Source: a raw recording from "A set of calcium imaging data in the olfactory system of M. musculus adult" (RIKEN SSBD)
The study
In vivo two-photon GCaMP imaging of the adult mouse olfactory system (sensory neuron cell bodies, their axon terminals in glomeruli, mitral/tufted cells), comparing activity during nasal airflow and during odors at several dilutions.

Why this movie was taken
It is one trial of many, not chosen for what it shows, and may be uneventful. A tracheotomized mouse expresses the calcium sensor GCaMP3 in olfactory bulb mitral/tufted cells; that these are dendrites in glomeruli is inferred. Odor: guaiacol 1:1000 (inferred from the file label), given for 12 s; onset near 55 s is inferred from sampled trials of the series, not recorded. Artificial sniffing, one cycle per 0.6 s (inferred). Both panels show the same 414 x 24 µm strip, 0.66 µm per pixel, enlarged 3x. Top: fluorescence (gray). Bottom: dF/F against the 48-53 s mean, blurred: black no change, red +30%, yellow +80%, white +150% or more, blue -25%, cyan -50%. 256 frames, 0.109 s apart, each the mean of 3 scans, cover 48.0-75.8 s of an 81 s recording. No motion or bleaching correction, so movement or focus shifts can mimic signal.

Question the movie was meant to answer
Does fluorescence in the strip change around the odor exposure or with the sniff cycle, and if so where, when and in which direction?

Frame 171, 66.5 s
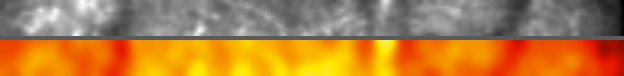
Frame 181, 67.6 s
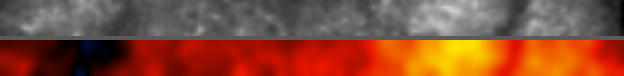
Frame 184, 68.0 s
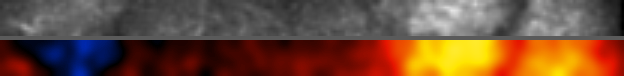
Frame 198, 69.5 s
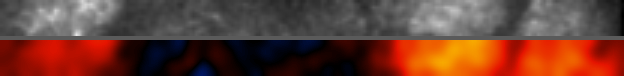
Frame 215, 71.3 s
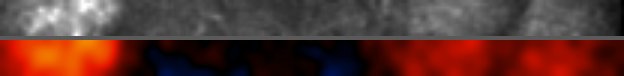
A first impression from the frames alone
When the first patch misses a sniff response, the late glomerulus skips its trough and surges. Seen: at odor offset the first patch fails to respond to the sniff due near 67.7 s. The late glomerulus beside the border skips its usual trough, climbs to 75-80% at 68.0 s and reaches about 90% at 68.1 s, above its last highs during odor. Inference: if its rhythm were only a delayed copy of odor input, ending odor should shrink the next delayed peak and should not remove the trough before it. Losing trough and restraint together fits sniff-locked inhibition driven by the early glomeruli, lifted for one cycle. An off response in its own sensory axons, or an airflow change when the valve switches, could do the same. The outermost glomerulus gains only about 10%, so release would have to be uneven.

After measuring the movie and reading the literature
A smell-sensing patch flares as the odor stops
In four of four recordings of one strip of mouse olfactory bulb, a patch that dips with each sniff while its neighbours peak stops dipping and brightens for one to two seconds as the odor ends and the neighbours go quiet; this could be a brake being released, but the cause was not tested.

The tests that would name a cause could not be run: imaging sensory axons in the same glomerulus, blocking GABA, and closing a blank valve with an airflow trace. What follows is seen in 4 of 4 trials of one glomerulus, in one strip with one odor.

SEEN. The first two patches answer guaiacol at once. The late glomerulus beside the sharp border rises slowly, then peaks when they trough: about 174 degrees from the first patch in the main movie, correlation with the middle patch about -0.9 at zero lag. At odor end the first patch misses the sniff response due near 67.7 s. The late glomerulus skips its trough and reaches 159% at 68.06 s. Here the excess is modest: 31 points over its last three peaks, but 3.5 over its maximum of the previous 2.4 s. The repeats settle it. In all four trials the surge comes 0.76-0.87 s after the last early-patch peak, the two-cycle mean rises more than in any placebo window during odor, and 18 of 18 blocks of the glomerulus rise. It lasts about two seconds, not one cycle. Movement, saturation, scattered light and display gamma do not explain it.

TESTED BY MODEL. A fixed delayed copy of the middle patch, fitted on odor frames, under-predicts the offset in 40 of 40 fits, by 42-97 points. Subtracting the middle patch errs by -39 to +13. This supports the reader's argument against a delayed copy.

AGAINST. Within odor the two models do equally well. Fixed inhibition predicts far too much late activity (80-120% against 31-33%) and too much baseline ripple, so the glomerulus needs its own decaying drive and a brake that scales with it. Forecasts for the outermost glomerulus depend on the fitting window, so uneven release is undecided. Amplitudes do not covary cycle by cycle, and a weak antiphase rhythm survives when the middle patch is nearly quiet.

INFERRED. Release from sniff-locked inhibition remains the best reading, at about 50%. The main rival is the glomerulus's own sensory input, such as an off response or slow clearance past a non-monotonic receptor. An airflow pause is unlikely, because the outermost glomerulus keeps its 0.6 s rhythm. Glutamate imaging found little evidence for lateral suppression of mitral/tufted cells, so the site is open.

Off responses in mitral/tufted glomeruli, with release from inhibition proposed, are in print (PMC13066794). What is left is a sniff-resolved case in a strongly excited glomerulus. The source paper could not be read and may show it.

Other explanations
(a) L's own input: a sensory off response, slow odor clearance past a non-monotonic (high-affinity) receptor, or relief from receptor saturation (about 33%). For: L and O outlast A/B by seconds; L's drive must in any case be its own and decay slowly. Against: no matching surge while concentration rises, L climbs slowly at onset (half-rise 1.0-1.4 s). Untested without sensory-axon imaging.
(b) Rebound of L's cells or a network off response unrelated to the missed sniffs of A/B (about 12%). For: off responses are published. Against: does not by itself explain the antiphase rhythm.
(c) Airflow pause at the valve switch (about 4%). For: A and B both lose sniff responses. Against: O keeps peaks about 0.6 s apart through the gap (other3: 67.2, 67.8, 68.4, 69.0 s). A flow change sparing O is not excluded.
(d) Fixed delayed copy of the early glomeruli's input: disfavoured, under-predicts L in 40 of 40 fits, although it fits the odor period equally well. An independent late input of changed time course is rival (a), not this one.
(e) Motion, focus, scattered light, saturation or display scaling (about 1%): see checks.

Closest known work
NEAREST OPENED: PMC13066794 (iScience 2026): M/T glomerular dendrites in awake mice show off responses anticorrelated with on responses, including rebound after suppression, and the authors suggest release of odor-evoked inhibition. Same: offset activation of M/T glomeruli, release proposed. Left as new: a glomerulus strongly excited during odor, resolved by sniff, whose offset surge agrees with its antiphase coupling to early glomeruli. The passages read show no sniff-cycle analysis; the whole paper was not read.

PMC3578271 (opened): juxtaglomerular neurons with off responses locked to odor end. Differs: interneurons near glomeruli.

PMC8059884 (opened): M/T suppression nearly always accompanied by less glutamate input, little evidence for lateral suppression of M/T cells. Counts against direct lateral inhibition but not presynaptic inhibition.

PMC11908152 (opened): non-monotonic M/T glomeruli attributed to interglomerular inhibition; no offset or rebound passage matched.

PMC6397952 (opened): M/T cells signalling concentration decrements; spikes, concentration steps.

PMC3610170 (opened): offset responses can come from sniff bursts in awake mice; here the sniff is artificial.

PMC8578712 (opened) and PMC5719977 (opened): no relevant passage matched.

PMC6367436 (abstract only): strong lateral inhibition is scarce.

PMC4633092 and PMC3761593 (Patterson, odor afterimage) could not be opened.

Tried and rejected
Cycle-by-cycle correlation of B and L amplitude gave no relation. Deconvolution in a check has no effect, because the same kernel is applied and removed, so those fits are lagged regressions. Single fits for O looked good from 58.9 s, but ten fitting choices showed the O forecast is not robust, so the earlier idea that release need not be uneven is withdrawn. Held-out forecasts within odor do not favour inhibition over a copy. The first registration attempt failed on an argument and was rerun. The main surge's z of 1.7 against earlier peaks is weak; the claim rests on two-cycle means and repeats.

